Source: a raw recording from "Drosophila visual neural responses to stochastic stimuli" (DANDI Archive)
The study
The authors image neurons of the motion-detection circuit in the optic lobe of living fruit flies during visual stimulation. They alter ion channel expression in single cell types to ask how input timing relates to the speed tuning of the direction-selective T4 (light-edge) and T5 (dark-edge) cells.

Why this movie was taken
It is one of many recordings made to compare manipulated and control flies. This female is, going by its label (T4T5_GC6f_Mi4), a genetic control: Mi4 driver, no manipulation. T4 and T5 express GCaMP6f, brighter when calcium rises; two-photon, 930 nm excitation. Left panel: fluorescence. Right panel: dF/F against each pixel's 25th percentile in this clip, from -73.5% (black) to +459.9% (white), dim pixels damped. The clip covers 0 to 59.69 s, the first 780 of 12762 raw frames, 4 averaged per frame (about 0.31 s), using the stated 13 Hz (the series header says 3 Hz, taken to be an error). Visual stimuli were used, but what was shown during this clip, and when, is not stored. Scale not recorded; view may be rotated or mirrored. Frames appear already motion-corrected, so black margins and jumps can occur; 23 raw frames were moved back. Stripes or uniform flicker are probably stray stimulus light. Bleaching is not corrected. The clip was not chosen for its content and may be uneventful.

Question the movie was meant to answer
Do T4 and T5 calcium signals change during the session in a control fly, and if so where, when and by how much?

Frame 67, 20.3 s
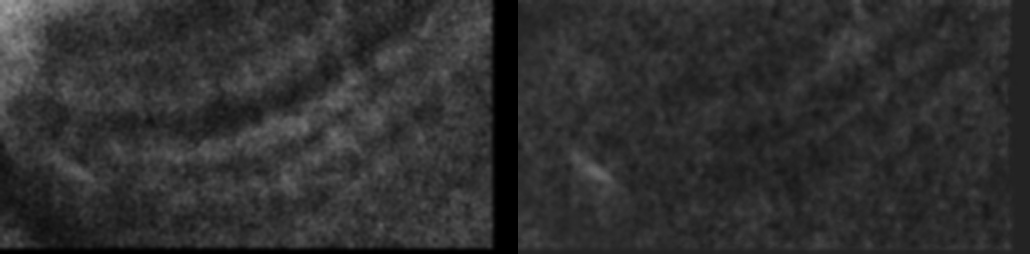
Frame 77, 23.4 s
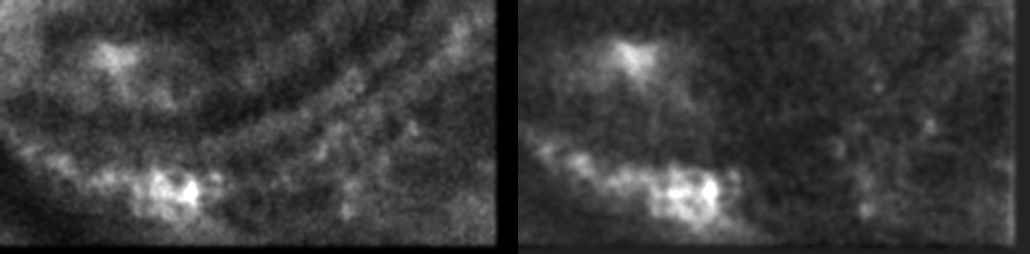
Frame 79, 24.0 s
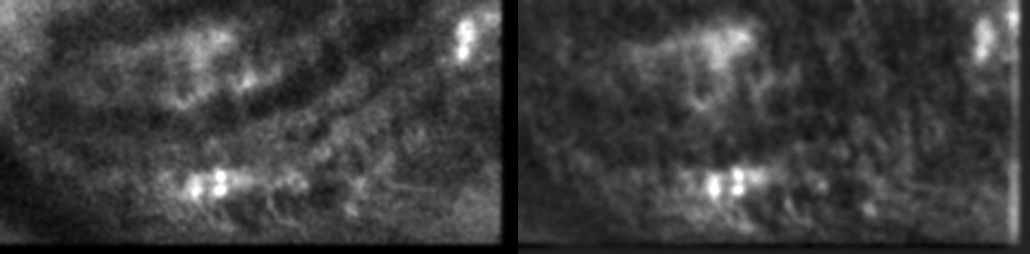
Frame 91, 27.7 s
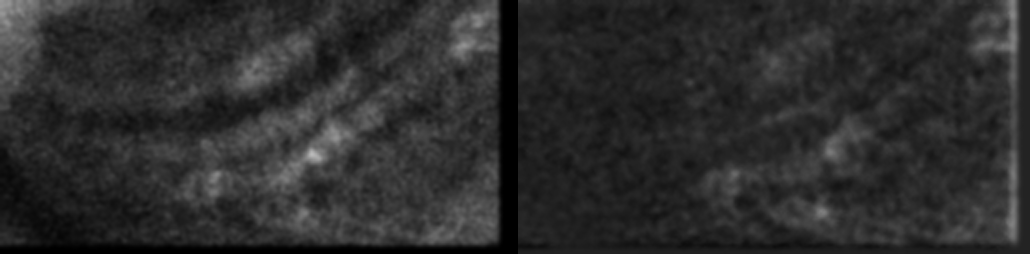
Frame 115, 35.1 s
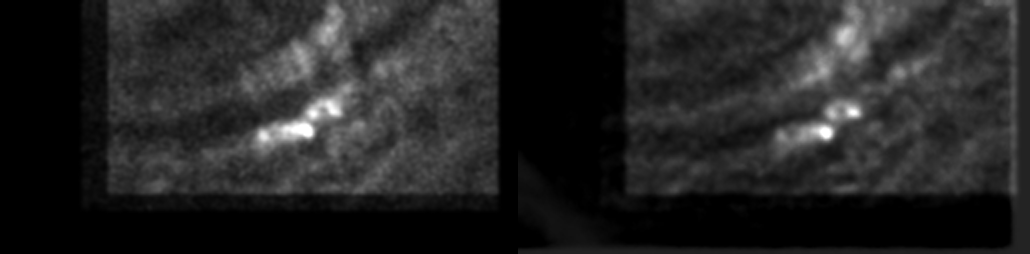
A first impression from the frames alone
A late two-spot event and thin-process aftermath recur about 24 s apart, after bright passes travelling in opposite directions. At 15.1 s two compact foci light up in the far outer bands, and by 16.9 s thin branching processes are visible beside them near the edge. At 39.1 s a similar pair and branching processes appear in nearly the same place, with faint processes left at 40.9 s. The gap matches two of the roughly 12 s stimulus steps, and both events come about 7 s after the background starts to brighten. The notes treated them as separate local events. The first and third passes ran in opposite directions, so a purely direction-selective response to the front should not recur at the same site and delay. Inference: a set of neurites may be locked to the bright cycle through a later stimulus feature, a luminance signal or a delayed input. Chance spontaneous activity remains possible with two repeats.

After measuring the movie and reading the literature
One fine neurite lights late in two cycles
In one fly's motion-detecting cells, a single fine branch lit up some seconds after each of two light-on passes had gone by; the rest of the supposedly repeated two-spot flash did not repeat, and two cycles are too few to say whether the stimulus caused it.

The key test could not be run: whether this spot lights in later cycles of the full recording. With 60 s and no stimulus log, there are two cycles and the cause is untested.

T4 and T5 cells signal moving light and dark edges. Four waves cross this field, two each way, while the background brightens about every 24.4 s. The other five flies show a similar schedule. Calling the waves light and dark edges is inference.

The first reader saw two spots and thin branches at the far right near 15 s and again near 39 s. Both flashes are real, but 0 of 2 spots repeat as the same pair. The upper spots are about 17 pixels apart, and the first one's site is silent during the second event. The lower spot is two neighbouring neurites. Unmixing them with templates taken outside the first event shows neurite X alone at 14.2-15.4 s, then neurite Y at 16.0-17.2 s, and Y alone at 38.2-41.2 s. X fires again at 24.9 s, when the second wave is due, so it looks like an ordinary edge response.

What does repeat is Y and the vertical process beside it, in 2 of 2 bright periods. Y is near-silent in three quiet windows and in the light-on passes, though it is also active in both dark-edge passes, less strongly. It comes 22.8 s apart, about 1.6 s short of the period, and differs twofold in size.

Re-checking found evidence against my first reading that chance was enough. All 4 same-site pairs between the bright holds fall within 1.7 s of the period, against 0.68 or 1.86 expected (P 0.0025 and 0.030). A central patch follows Y in both holds. This is not proof: the tests are post hoc over six movies, three pairs belong to one weak patch event, the fourth wrongly joins X to Y, and Y's own peak lag misses the window. The whole-field hold correlation is only about 1.3 SD above its shifted null. Of five other movies, none shows a clear counterpart; one has a similar statistical excess, but its two events look different.

Averaging four frames or the display cannot make events lasting seconds; a refocused plane is unlikely because X and Y separate within the first event, before the large jump.

The source paper could not be opened. Of those opened, the nearest (PMC13211874) shows T4/T5 responses to edges and full-field light, averaged; in the passages read, none describes a single late neurite.

Verdict: flashes seen; repeated pair not seen; one neurite repeats in two cycles; stimulus locking undecided, about 30%.

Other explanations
1. Stimulus-locked late response of Y, the vertical process and perhaps the central patch (about 30%). For: Y in 2 of 2 bright holds and near-silent in three quiet windows; the order Y then patch in both holds; P 0.0025 and 0.030. Against: n of 2, the slip, the post hoc tests, weak patch in hold 2, dark-edge activity. Whether it would be a delayed input, luminance, or an unrecorded later stimulus feature is untested.

2. Same pair seen through a refocused plane (about 5%). For: large jump at frames 113-115. Against: bands re-register (r about 0.76-0.8), Y and the vertical process return in place, and X and Y separate within event A itself, before the jump.

3. Artefact (under 3%). Averaging 4 frames cannot create 2-4 s events, though it blurs order below 0.3 s. The 25th-percentile dF/F panel was not used. The single plane can merge stacked neurites. The 60 s excerpt is what limits this to two cycles. Frame 127's margin does not make event B, seen in its neighbours.

4. Fly movement or state (about 2% alone): no behaviour data.

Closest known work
Nearest opened: PMC13211874 (passages). T4/T5 axon terminals, GCaMP6f, full-field ON/OFF flashes and moving ON/OFF edges; C2 and C3 suppress T4 responses to full-field ON. Same: cells, indicator, non-motion light responses exist. Differs: averaged responses. What is left as new is only a single neurite active seconds after each of two brightenings, unproven as a response.

PMC5582866 (passages): each layer has a near-uniform preferred direction, selectivity about 0.8 for ON and OFF edges. Explains direction-dependent bands; no late single-neurite event in the passages read.

PMC5047565 (passages): topographic T4/T5 terminal responses by layer, with patches responding only to certain diagonal directions. Gratings, no delayed single-neurite event in the passages read.

PMC8371135 (opening only): ON information reaches T5 through Tm2, Tm9 and CT1; a possible route only.

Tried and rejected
My first conclusion, that chance was adequate, rested on P of at least one pair (0.19). Testing the observed count of four gave P 0.0025 and 0.030, so the verdict moved from "not supported" to "cannot tell". My earlier "lower locus recurs and fires again at 24.9 s" is also corrected: that third firing is mostly X. A hold-event test using each pixel's own noise missed the visible spot and was discarded. A registration script failed and was replaced. Far-right frame correlation peaked at 22.8-23.1 s, close to Y's lag, but it mixes edge passes with holds and is not proof. Pooled event times were not decisive because edge passes in other flies overlap the hold windows.

